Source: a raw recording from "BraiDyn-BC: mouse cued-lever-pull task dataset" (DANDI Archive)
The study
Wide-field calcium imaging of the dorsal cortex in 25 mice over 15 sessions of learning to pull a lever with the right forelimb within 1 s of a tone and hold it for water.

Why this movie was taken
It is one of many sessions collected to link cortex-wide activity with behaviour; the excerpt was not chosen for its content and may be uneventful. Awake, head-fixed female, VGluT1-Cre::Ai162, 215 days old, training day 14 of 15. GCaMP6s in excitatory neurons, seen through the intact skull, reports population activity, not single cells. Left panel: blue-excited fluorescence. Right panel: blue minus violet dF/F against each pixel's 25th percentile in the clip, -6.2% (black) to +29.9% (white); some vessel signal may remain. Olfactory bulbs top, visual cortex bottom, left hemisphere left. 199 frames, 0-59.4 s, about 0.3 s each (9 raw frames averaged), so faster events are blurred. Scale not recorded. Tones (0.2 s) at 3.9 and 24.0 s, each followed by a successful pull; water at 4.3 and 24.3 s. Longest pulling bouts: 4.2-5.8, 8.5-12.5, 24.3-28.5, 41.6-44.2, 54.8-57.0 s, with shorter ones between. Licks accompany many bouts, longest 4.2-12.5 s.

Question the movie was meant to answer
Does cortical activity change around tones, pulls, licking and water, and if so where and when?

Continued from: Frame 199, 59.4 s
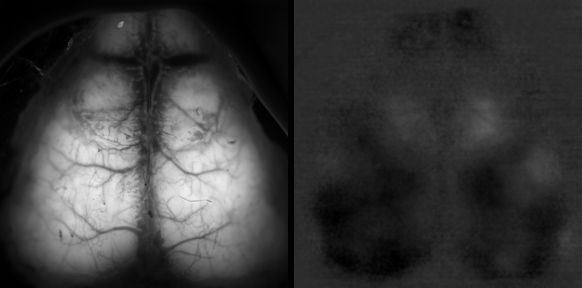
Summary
Excitatory neurons report population firing through GCaMP6s, and dorsal cortex switched among recurring network patterns that mostly followed the mouse's own pulls. The commonest sequence was a two-sided frontal and lateral sensorimotor surge, then paired limb-trunk activity, then quiet. It followed the tone at 24.0 s, with limb-trunk activity held at 27.0-28.8 s, and recurred without a tone at 41.4-44.4 and 54.6-57.0 s. A brief version at 52.5-53.4 s accompanied a 0.3 s pull. The other short pulls (15.0, 17.1, 20.1, 29.8, 32.7, 35.5, 38.5, 47.3 and 50.2 s) were each followed by weaker, variable rises. The first cued pull, from 4.2 s, joined a broad rise that began near 2.4 s, and limb activity then lasted through licking. Between pulls, medial frontal and retrosplenial cortex rose around quiet limb-trunk cortex (19.2, 37.2, 46.8 s). Deep troughs came at 2.1, 36.9 and 54.0-54.3 s, with visual troughs at 18.6 and 49.5 s. Frontal drive probably reflects starting a movement, and limb-trunk activity posture and limb feedback. The large surges were in the blue-excited signal, with little change in the implied violet signal over cortex, and most faded about as GCaMP6s does (half in 0.4-0.65 s in other mice, PMC4177405), so they are mainly calcium. Midline vein flares are vascular or movement signal.

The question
The movie answers partly. Cortical activity clearly changes around pulls: frontal motor and lateral sensorimotor cortex surge at onset (peaks 24.3, 41.7, 52.5, 54.9 s), and limb-trunk cortex stays active during holding (25.8-28.8, 42.3-44.4, 55.2-57.0 s). Limb cortex rose after pull onsets more than after shifted times. No consistent left-hemisphere bias marks the right-limb pull, and the right is often stronger, strikingly at 33.0 s. A tone-specific response is not shown: there are only two tones, activity was already rising before both, and untoned surges look similar. Water arrives 0.3-0.4 s after each tone, during pulling, so its effect cannot be isolated. Licking overlaps most pulls, but limb-trunk activity continued in holds without licks (42.4-44.2 and 55.2-57.0 s), and forelimb activity grew at 5.8-8.4 s while the mouse licked without pulling. Neither movement alone explains it.

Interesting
First, the largest surges began in the same 0.3-0.6 s as a pull, but a resting recording of this mouse shows at least six equally abrupt surges with no pull within half a second. They may be arousal or unrecorded movement, or aberrant synchronous events known in some GCaMP6 lines (PMC5604087); this line was not shown to have them. A midline pattern came before the surges at 24.0, 39.0 and 52.5 s, but not 41.4 or 54.6 s, so it is not required. Confidence in any role is low. Body and pupil video with cortical electrodes would help.

Second, both visual cortices flipped from trough to near-ceiling at 23.1 s, then faded over 0.3-0.9 s. The rise is in blue fluorescence, and a delayed violet dip of about 5 points resembles blood inflow after firing. It could be a rebound volley, a response to light or an aberrant burst. Confidence in a neural origin is moderate to high, in its cause low. A light log and visual-cortex electrodes could decide.

Third, the olfactory bulbs often brightened with limb-trunk activity (30.9, 44.4, 48.3, 56.4 s), but stayed low at 50.7 and 53.1 s. Sniffing may accompany some body movements without being tied to them. Confidence is low to moderate; recording respiration and facial movement would test this.

